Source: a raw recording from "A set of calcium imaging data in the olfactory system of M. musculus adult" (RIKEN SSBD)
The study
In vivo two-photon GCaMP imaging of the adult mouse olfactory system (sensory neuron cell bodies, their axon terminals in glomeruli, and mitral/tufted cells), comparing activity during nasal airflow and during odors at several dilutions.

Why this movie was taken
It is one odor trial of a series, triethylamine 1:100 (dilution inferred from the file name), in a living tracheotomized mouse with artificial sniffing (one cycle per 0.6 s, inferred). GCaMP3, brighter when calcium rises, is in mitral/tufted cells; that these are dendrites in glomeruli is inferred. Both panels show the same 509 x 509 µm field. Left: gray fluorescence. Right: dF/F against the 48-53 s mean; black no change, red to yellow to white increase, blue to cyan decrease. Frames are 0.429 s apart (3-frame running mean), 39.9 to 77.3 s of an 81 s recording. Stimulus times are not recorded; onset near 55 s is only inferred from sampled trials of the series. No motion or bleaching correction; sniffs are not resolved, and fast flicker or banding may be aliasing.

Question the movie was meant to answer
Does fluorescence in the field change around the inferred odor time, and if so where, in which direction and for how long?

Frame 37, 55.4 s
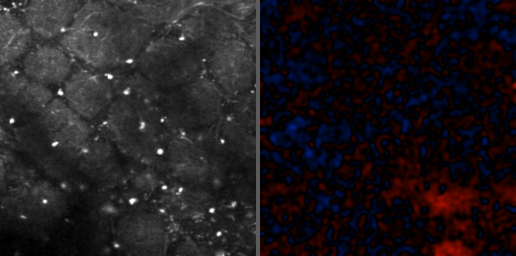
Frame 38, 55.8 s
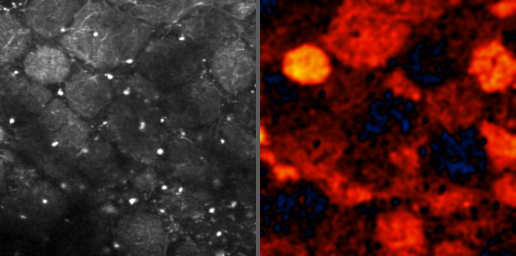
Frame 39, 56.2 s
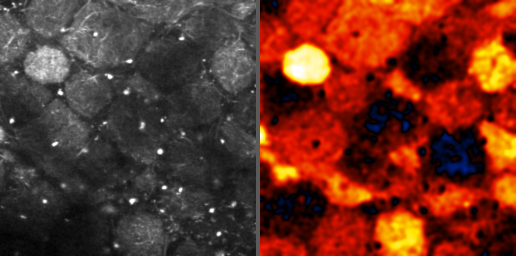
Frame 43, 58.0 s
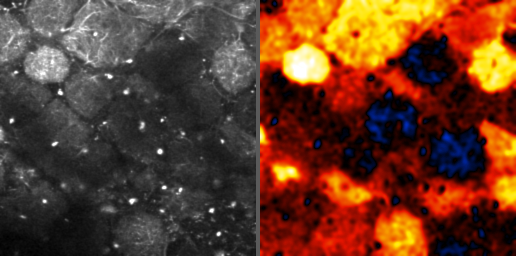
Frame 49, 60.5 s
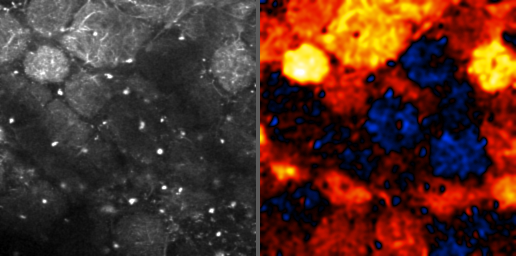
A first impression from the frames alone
One patch passes through rise, suppression and a strong, lasting rise after the odor. Frames show this patch among the first tissue to rise (55.4 s). It is back slightly below rest by 58.0 s and low through about 60-67 s. It begins rising as excitation collapses elsewhere (68.7 s), reaches about 30% and still remains raised at 77.3 s. Notes say the rise survives realignment and both repeats show the same sequence. Off-responses are known but uncommon. The combination of brief excitation, inhibition and an after-response larger than the on-response is the least ordinary time course here. Inference: rebound from inhibition, release from a neighbour's inhibition, or input evoked by odor removal or an airflow change. The adjoining bright-spot neuropil is excited during the odor and low afterward, so the two look like a mirrored pair. Focus change and a low baseline, which inflates dF/F, remain possible.

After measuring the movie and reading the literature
Two spots light up again after odor
In three of three trials in one mouse, two neighboring spots in the brain's smell center brightened for one to two seconds when the odor was judged to arrive, fell to or just below their resting level, then brightened again for eight or more seconds as most of the field switched off.

In all three trials of this field, one small patch at the lower edge brightens when odor is inferred to arrive, loses the signal within one to two seconds, stays slightly below rest, and brightens again as most of the field switches off. Mean signal at 60-67 s is -10, -6 and -10%, and at 71-75 s +51, +36 and +33%; it is still raised at the end of the excerpt. A second area nearby has the same two rises in 3 of 3 trials, but dips clearly in only 2 of 3.

Several measurements narrow the first reading. The late rise is larger than the first in only one trial, and smoothing blunts the first peak; it is longer, not reliably larger. The sequence is not confined to one patch: a central glomerulus shows a weak version in 3 of 3. The supposed mirror is the band above, and it opposes the patch only after both have risen together.

Drift, in-plane blur and noise do not explain it: imposed shifts or blur change the areas by less than 4%, and the same three-phase test at baseline pseudo-times finds no pixel there. The running mean cannot make an eight-second rise, and raw fluorescence rises as well as dF/F. A repeatable depth shift remains untested, since there is no reference channel.

The cause is untested. Release from odor-driven inhibition is my leading account, about 40%: the patch is excited, is cut off while neighbors stay active, and starts to recover within one frame of their fall in 3 of 3. Depth of suppression elsewhere does not predict a late rise, so simple rebound is weaker, though the central glomerulus keeps it alive. A low-concentration window in the sensory input is possible, but the immediate start speaks somewhat against it, and similarity between early and late maps clearly beats chance in only one trial. Published glutamate imaging also warns that suppressed mitral/tufted signals often reflect suppressed input.

The kind of event is known. The nearest paper opened shows persistent, inverted OFF patterns in mitral/tufted glomeruli, and OFF responses occur in 2% of responding glomerular regions in another. What is left is a repeatable on-low-on patch to this odor in one mouse. The source paper was not found. A blank, changed duration, lower dilutions and sensory-axon imaging would decide.

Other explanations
(1) Concentration window in the sensory input or receptor (active at low concentration on rise and washout, blocked or inhibited at high): about 25%. For: brief on, long late phase. Against: the edge rise begins with the first fall of other glomeruli in 3 of 3 rather than after a delay; resemblance of the on-map and late map beats a shifted-map null clearly in 1 of 3 trials (r 0.64), is borderline in one (0.34, p 0.047, a rough null because shifts overlap), and fails in one (0.28, p 0.14). No other dilution available.
(2) Simple post-inhibitory rebound: about 15%. For: the central glomerulus also dips and weakly overshoots in 3 of 3. Against: in 66-127 suppressed 8-px tiles, suppression depth outside the patch does not predict the late signal (r -0.01, 0.12, 0.09; medians -8, -5, -11%), and the dip is absent in one trial of the second area although it re-rises +21%.
(3) Release from the one adjoining band: starts coincide and traces oppose after 58 s, but many areas fall together and both rise at onset. It is a specific form of the leading mechanism, unproven.
(4) Valve, airflow or mechanosensory response at odor end: about 10%; no flow trace.
(5) Odor-linked z-shift, hemodynamics or dF/F inflation: about 10%. Raw F rises, local structure correlation stays at or above 0.936 and imposed blur matching that correlation gives at most about 3%, but in-plane blur does not imitate new tissue entering the plane.

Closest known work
Nearest: PMC13066794 (opened). Same: mouse mitral/tufted glomerular dendrites, persistent OFF patterns anticorrelated with ON patterns, and mention of rebound excitation after suppression. Differs: awake, GCaMP6f, 5 s odor, population vectors, nearly mutually exclusive ON and OFF sets. Left as new: one patch that is on, low, then on again at 1:100 triethylamine, in 3 of 3 trials of one mouse.
PMC3578271 (opened): 2% of responding glomerular regions and 3% of responding juxtaglomerular cells have OFF responses, whose latency follows odor duration; rebound firing in 4 of 7 inhibited neurons. Differs: juxtaglomerular population; no on-low-on response in passages read.
PMC4219419 (opened): occasional off-responses in mitral cells, none in almost 1000 external tufted cell-odor pairs. Differs: cell bodies.
PMC8059884 (opened): glutamate onto M/T dendrites, biphasic in 3.5% of pairs; suppressed M/T calcium nearly always accompanies suppressed glutamate, which argues for a presynaptic or input cause over postsynaptic lateral inhibition. No late re-rise in passages read.
PMC11908152 (opened): nearly half of M/T glomeruli rise then fall with concentration, modeled by interglomerular inhibition; it says the fall is not rapid adaptation but a smaller response during odor, unlike the brief on-phase here. 
PMC7335155 (opened): sensory neuron antagonism; no match for offset, rebound or block.
PMC6056506 (abstract only): TAARs set amine thresholds; no tested link to this patch.

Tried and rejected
Rejected as causes: xy-drift and registration, in-plane blur, noise (pseudo-time null 0 px at lower right in 3 of 3), bleaching (flat 40-48 s baseline), field-wide late brightening (median tile -6, -3, -4%). Smoothing is the main reason the late response can look larger than the on-response.
Withdrawn after the check: 'only these two areas', because the central glomerulus has a weak version in 3 of 3; the 1.1-1.3 s lag as evidence for washout, because starts coincide; on-map/late-map resemblance as general support, because it clearly beats the null in 1 of 3.
Processing: the 3-frame mean can blur times by about one frame (0.43 s) and lower the brief peak, but cannot create a rise lasting over 8 s. dF/F with no offset subtraction scales amplitudes, not the sign or sequence. There is no projection in depth. The excerpt ends at 77.3 s, so the full duration is unknown. Mechanism probabilities are judgments.

